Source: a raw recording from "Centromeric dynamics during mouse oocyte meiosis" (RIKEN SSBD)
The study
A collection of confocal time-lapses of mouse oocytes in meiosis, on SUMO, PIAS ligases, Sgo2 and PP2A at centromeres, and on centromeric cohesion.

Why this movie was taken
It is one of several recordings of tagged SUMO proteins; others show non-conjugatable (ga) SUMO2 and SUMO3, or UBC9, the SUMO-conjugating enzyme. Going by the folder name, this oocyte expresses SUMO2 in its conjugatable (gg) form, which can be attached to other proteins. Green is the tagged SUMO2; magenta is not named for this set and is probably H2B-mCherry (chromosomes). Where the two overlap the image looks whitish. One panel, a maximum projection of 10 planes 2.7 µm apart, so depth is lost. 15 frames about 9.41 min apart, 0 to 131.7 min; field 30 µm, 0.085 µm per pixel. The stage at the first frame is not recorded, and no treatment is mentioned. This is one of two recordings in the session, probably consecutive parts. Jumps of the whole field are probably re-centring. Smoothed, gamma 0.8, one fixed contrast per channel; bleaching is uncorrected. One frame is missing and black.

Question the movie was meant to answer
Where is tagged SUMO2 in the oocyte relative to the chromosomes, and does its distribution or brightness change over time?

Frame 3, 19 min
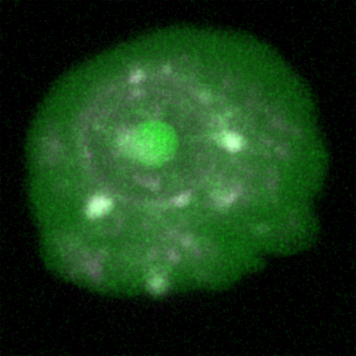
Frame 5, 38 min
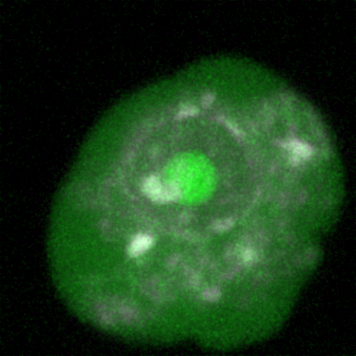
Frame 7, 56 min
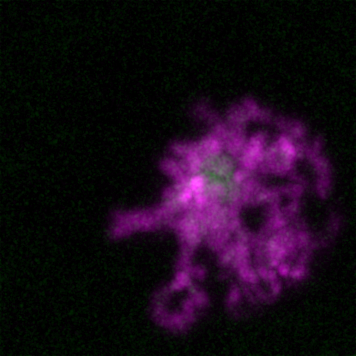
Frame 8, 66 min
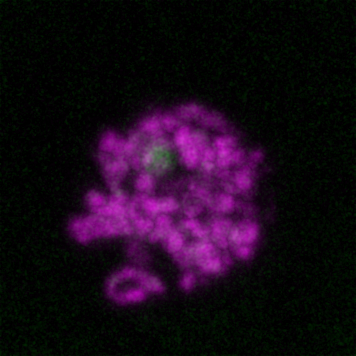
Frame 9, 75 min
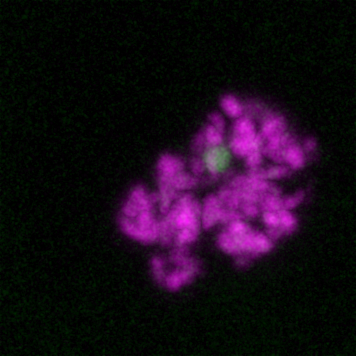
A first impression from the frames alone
SUMO2 leaves its bound sites while the nuclear border is still sharp. Frames: between 38 and 47 min the sphere vanishes, clump enrichment falls from about 3 to 1.6 times the nucleoplasm, and chromatin-poor nucleoplasm brightens by about 40-50%, yet the border still holds SUMO2 in. Bleaching or leakage would dim the nucleoplasm. Inference: CDK1-driven release, SENP deconjugation or loss of SUMO-binding partners frees SUMO2 within about 10 min, before the permeability barrier fails. A similar clump drop with non-conjugatable SUMO3 and with UBC9 points to a general change in nuclear binding.

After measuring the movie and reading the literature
SUMO2 spreads out just before nuclear breakdown
In the last frame before a mouse egg's nucleus opened, tagged SUMO proteins or their conjugating enzyme had lost much of their concentration on chromatin clumps in 4 of 5 oocytes while a nuclear border was still visible, but the cause is untested.

The main limits come first. The cause is untested: no kinase, SENP or permeability reporter is present, and the only SUMO2ga movie opened starts after nuclear breakdown. The sphere was not shown to vanish, and release alone does not account for the brighter nucleoplasm.

What is seen is a late change in where SUMO sits. Before nuclear breakdown, tagged SUMO2 is diffuse in the nucleus and concentrated on chromatin clumps and, in this oocyte, in a sphere about 4 um wide. In the last frame with a border, SUMO2 excess per unit H2B falls below every earlier reading in 6 of 6 clumps (0.04-0.43 against 0.64-1.28 in 30 readings), although a mild decline had begun earlier. Nucleoplasm rises 41% in all quadrants. The border stays sharp and green outside does not rise until the next frame.

The clump loss occurs in 4 of 5 oocytes that show this stage: two SUMO2gg, one SUMO3ga and one UBC9. The second SUMO3ga oocyte does not show the full step; it had leaked by the next frame. Individual clumps overlap earlier values in L23 and L5. A nucleoplasm rise accompanies the loss in 3 of 5; UBC9 falls 40% and may already leak. As non-conjugatable SUMO3 and UBC9 take part, deconjugation of the tag is not required, on one oocyte each. General loosening of binding partners fits best, as inference.

Two corrections to the first reading. A green body is visible again at 56 min and condenses to a dot that lasts to the end; under bright nucleoplasm a maximum projection would hide it at 47 min. Its identity with the sphere is inferred. Second, the sphere holds about 1% excess of nuclear SUMO2, and the mean of the nuclear core rises 12-15% in both SUMO2gg oocytes but not in SUMO3ga L5. Import, influx or a nucleus smaller in depth must add to it.

Could the projection have made this? It exaggerates the loss of contrast and may contribute to the rise, but it should not lower clump SUMO while H2B in the same clumps holds steady.

The nearest opened paper, PMC9194678, places SUMO on oocyte heterochromatin and in nucleolar dots in mostly fixed cells; PMC8823707 shows waves of chromatin release before envelope breakdown in somatic cells. What is left as new is the live timing in these few oocytes. The source paper could not be read. The deciding test is full-depth imaging every 30-60 s with a permeability reporter, unclipped cytoplasm and SUMO2ga.

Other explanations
1) SENP deconjugation of tagged SUMO2. Seen against: clump loss also in one non-conjugatable SUMO3 oocyte and in UBC9 (one oocyte each, and the second SUMO3ga did not show the full step). Loss of endogenous SUMO conjugates or partners stays open. About 20%.
2) Chromatin reorganisation passively dilutes SUMO. For: chromatin looks more spread and fibrous at frame 6. Against: SUMO excess per unit H2B falls in 6 of 6 clumps, and the H2B-poor sphere dims too. About 10% as sole cause.
3) Early barrier weakening. For: UBC9 nuclear mean falls about 46% (0.532 to 0.289) with a border still visible, probably leaking already; early partial permeability is published (PMC8823707). Against for SUMO2 and SUMO3 L5: nucleoplasm rises. Influx not excluded. About 20%.
4) Projection, depth or focus. A maximum projection exaggerates loss of contrast when nucleoplasm rises and can hide the sphere; it could not by itself lower the absolute clump excess per H2B. Planes 2.7 um apart can miss a clump peak, but red would fall too. About 5% for the clump fall, about 30% for a contribution to the nucleoplasm rise.
5) Bleaching: excluded where nucleoplasm rises.

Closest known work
NEAREST, PMC9194678 (opened): mouse oocytes. Same: SUMO in nucleoplasm, on pericentromeric heterochromatin and in nucleolar dots; SUMO can leave heterochromatin (under proteotoxic stress); SUMO2/3 near MII chromosomes. Differs: mostly fixed cells; passages read give no time course in the minutes before nuclear breakdown.
PMC8823707 (opened): chicken DT40 mitotic entry. Same: proteins leave chromatin in waves before visible breakdown, lamin rim intact. Differs: somatic, proteomic; barrier already partly lost early; most interphase chromatin proteins stay until breakdown; my search for SUMO returned no SUMO passage.
PMC4616058 (opened, passages): SENP3 knockdown impairs breakdown and lowers SUMO-2/3 conjugates with unchanged localisation; no live release.
PMC3317942 (abstract only): CDK1 phosphorylation of UBC9 raises SUMOylation, against simple CDK1-driven loss.
Left as new: the live timing, in 4 of 5 oocytes, of SUMO-pathway clump loss inside a bordered nucleus.

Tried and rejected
SUMO2ga part 1 as the conjugation control: begins with condensed chromosomes. Green-on-red regression at frame 6 to find a hidden sphere: no localised sphere, only a broad gradient. Import from cytoplasmic loss: cytoplasm at display floor. Image-edge artefact of the nucleoplasm rise: repeated with image borders treated as nuclear edge, rise stays. Bleaching and laser change rejected. Part-1 SUMO2gg movies not opened; SUMO2ga part 1 suggests they follow breakdown.

